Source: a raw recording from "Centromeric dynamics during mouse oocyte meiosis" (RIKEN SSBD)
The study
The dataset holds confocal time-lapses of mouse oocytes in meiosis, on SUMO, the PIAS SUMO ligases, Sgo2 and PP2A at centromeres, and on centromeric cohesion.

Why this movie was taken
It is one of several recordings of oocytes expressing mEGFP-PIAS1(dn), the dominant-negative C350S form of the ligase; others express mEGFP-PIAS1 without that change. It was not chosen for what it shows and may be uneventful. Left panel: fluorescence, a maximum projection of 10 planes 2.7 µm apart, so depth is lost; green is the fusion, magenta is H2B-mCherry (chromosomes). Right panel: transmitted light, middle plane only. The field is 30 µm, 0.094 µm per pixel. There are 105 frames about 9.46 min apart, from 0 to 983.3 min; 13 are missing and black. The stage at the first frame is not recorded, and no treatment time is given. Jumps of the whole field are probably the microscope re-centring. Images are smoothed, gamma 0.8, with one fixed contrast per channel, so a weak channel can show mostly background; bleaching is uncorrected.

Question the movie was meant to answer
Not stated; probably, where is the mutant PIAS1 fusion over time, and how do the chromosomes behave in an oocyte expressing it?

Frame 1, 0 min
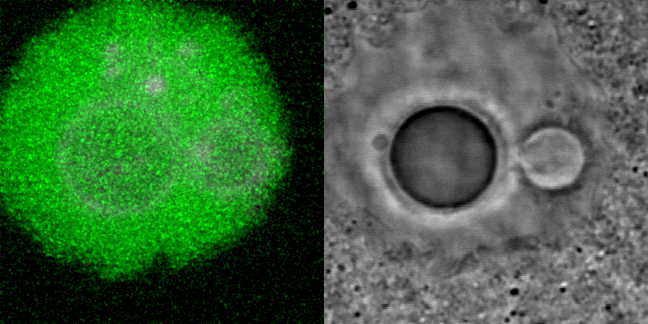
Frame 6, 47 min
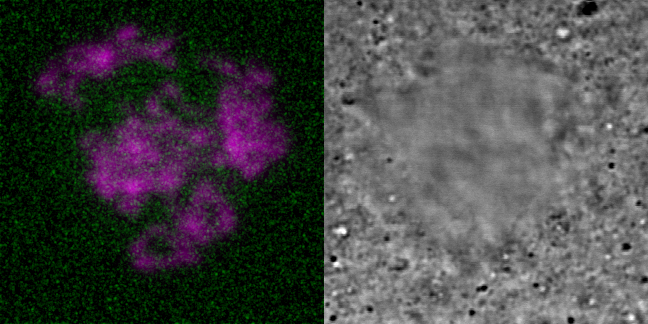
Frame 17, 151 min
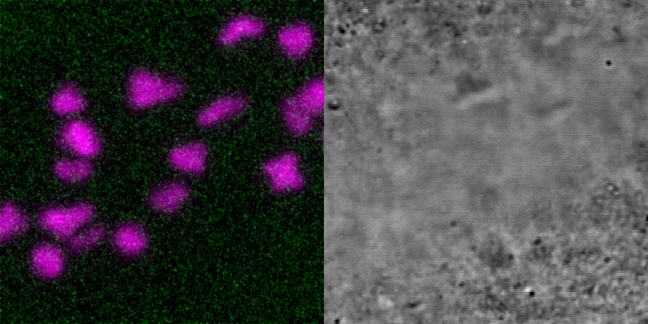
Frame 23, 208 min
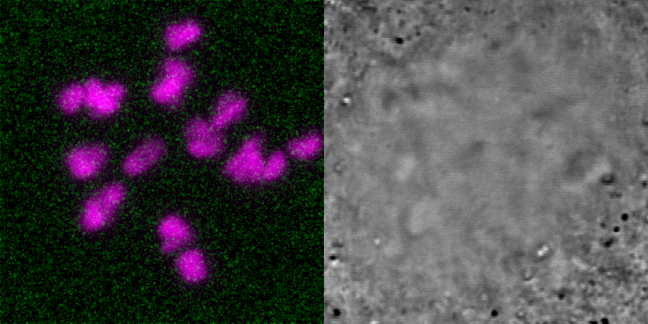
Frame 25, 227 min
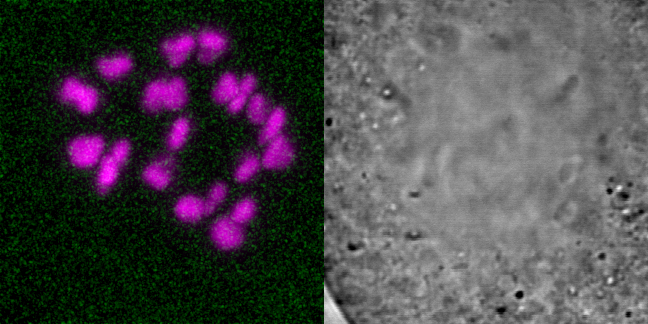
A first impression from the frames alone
PIAS1 without its catalytic cysteine shows no visible chromosome binding at any stage. mEGFP-PIAS1(dn) fills the nucleus, does not follow the chromatin, disperses at envelope breakdown and never forms convincing chromosomal or centromeric foci through both divisions. By the earlier comparison in these notes, three oocytes with unmutated PIAS1 show chromatin signal and bright foci around anaphase I and meiosis II, and two more mutant oocytes look like this one. A point mutation in a catalytic domain need not remove a ligase from its substrate. Retention may therefore depend on the ligase's own SUMO products (SUMO-SIM binding), on self-SUMOylation or on a correctly folded RING. A small bound pool could hide under the soluble signal before breakdown, or below detection afterwards.

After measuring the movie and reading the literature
Mutant SUMO enzyme not seen on chromosomes
In three of three mouse eggs examined, a version of the SUMO-attaching enzyme PIAS1 with one catalytic amino acid changed showed no measurable enrichment on the chromosomes, whereas in three of three eggs the unchanged enzyme did, most strongly around the first chromosome separation.

PIAS1 attaches SUMO to other proteins. These movies compare green-tagged PIAS1 with the C350S form, changed at its catalytic cysteine, in mouse oocytes passing through meiosis.

What could not be tested comes first. Nothing here separates loss of SUMO products from a damaged RING; a SIM mutant, a SUMO E1 inhibitor and FRAP would be needed. Raw planes are not available. At anaphase I the mutants have less cytoplasmic fusion than the unmutated oocytes, and only 2 of 3 mutants were seen to reach it.

Within those limits the observation holds: no measurable enrichment in 3 of 3 mutant oocytes, clear enrichment in 3 of 3 unmutated ones. Before the nucleus breaks down, green regressed on H2B gives a chromatin excess of 46-111% of nucleoplasm in unmutated oocytes and -3.5% to +0.6% in mutants. At frames 21-40 the unmutated fusion is 32-43% brighter on chromosomes than beside them; the mutant is 3-10% dimmer, perhaps because chromosomes and spindle exclude it. Around anaphase I the unmutated excess peaks at 150-280% with bright foci and threads; 2 of 2 mutants show no rise.

A chromosome-shaped signal of 10% of cytoplasm would shift the measure by about 0.09 against a spread of 0.03-0.06; small spots below about three times cytoplasm could be missed. Each mutant can be paired with an unmutated oocyte of similar approximate level, but at the same stage only L28 can: 1.45 versus 1.67 units, excess -0.05 versus +0.71.

Some measurements cut the other way. Unmutated PIAS1 is not always enriched: two oocytes show none just after breakdown, at near-black signal, and L15 loses it late. A few mutant frames reach +0.06 to +0.09, and unfitted mutant ratios looked positive near edges until corrected.

Maximum projection lifts the soluble background, 2.7 µm steps can miss small foci, and the synthetic signal was added after projection, so a weak pool could be lost. Projection alone cannot produce the difference, since both constructs were processed alike. Smoothing and per-movie contrast affect absolute levels more than within-frame ratios.

The nearest paper opened found the matching C351A mutant still at PML bodies in fibroblasts, through its SIM. The oocyte result is opposite, but cell type, substitution and site differ. Nematode PIAS works in a SUMO-SIM network on oocyte chromosomes, which makes a SUMO-docking explanation plausible, not shown.

The source paper was not found and the record has no text. Both constructs are labelled FigS2C, so the comparison is probably the figure itself. The finding is real in these six oocytes, probably already displayed, and its mechanism is open.

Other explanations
1. Damaged SP-RING fold or lost E2/substrate contact, independent of SUMO products. For: a RING cysteine change can do this (general knowledge), and C350S is not C351A. Against: C351A keeps SIM-dependent localisation in fibroblasts. About 35%.
2. Masking or site saturation by overexpression. For: mutant nucleoplasm before breakdown is 16-23 units versus 0.6-7. Against: the unmutated absolute excess (0.6-4.7 units) mostly exceeds the mutant error (0.14-0.40), and after breakdown mutant cytoplasm is not in large excess. About 10%.
3. Lower late expression hides weak foci. For: no level match at anaphase I, and poor spot sensitivity. Against: no enrichment at matched levels elsewhere. About 8% as the whole explanation; weak focal binding by the mutant is not excluded.
4. Projection, display, bleed-through or cell edge. Under 5%: both constructs are processed alike, and the same H2B gives no green excess in mutants.
5. Different chromosome state, not the fusion. Cannot explain frames 1-3; under 5%.

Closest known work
Nearest opened: PMC4907222 (passages read). PIAS1 at PML bodies is SIM-dependent; the catalytic mutant C351A keeps the localisation and SIM mutation abolishes it. Same: equivalent cysteine, tagged PIAS1, localisation read-out. Differs: opposite result for the catalytic mutant, interphase human fibroblasts, PML bodies. Left as new relative to it: loss of localisation of the cysteine mutant on meiotic chromosomes, unless Fig. S2C already shows it.
PMC5222697 (passages read): C. elegans PIAS (GEI-17) lies on oocyte meiotic chromosomes in a SUMO-SIM network and auto-SUMOylates; the passages I read do not locate a ligase-dead form.
PMC6679583 (passage read): GEI-17 and SUMO peak in early anaphase I; no catalytic mutant in the passage.
PMC11496499 (passages read): SUMO-site mutants of Aurora-B lose recruitment in mouse oocytes; a substrate, not the ligase.
Abstracts only: PMC5703878 (PIAS1 is an RNF4 target); PMC3334497 (PIAS1 acts on GATA4 independently of ligase activity).

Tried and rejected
Unfitted core/ring ratios gave apparent mutant enrichment (up to 1.69 before breakdown; 1.15-1.17 in L28 frames 71-90); rejected as edge effects after plane-fitted rings and in-nucleus regression. A bound pool of unmutated size hidden under soluble signal before breakdown: mostly rejected. Absence of foci is not used alone, because spot sensitivity is poor. The noise-based gain is uncertain by about twofold (slope and median-ratio estimates differ), so level matching is approximate. Folder other4 was not used because the five-movie allowance was spent.

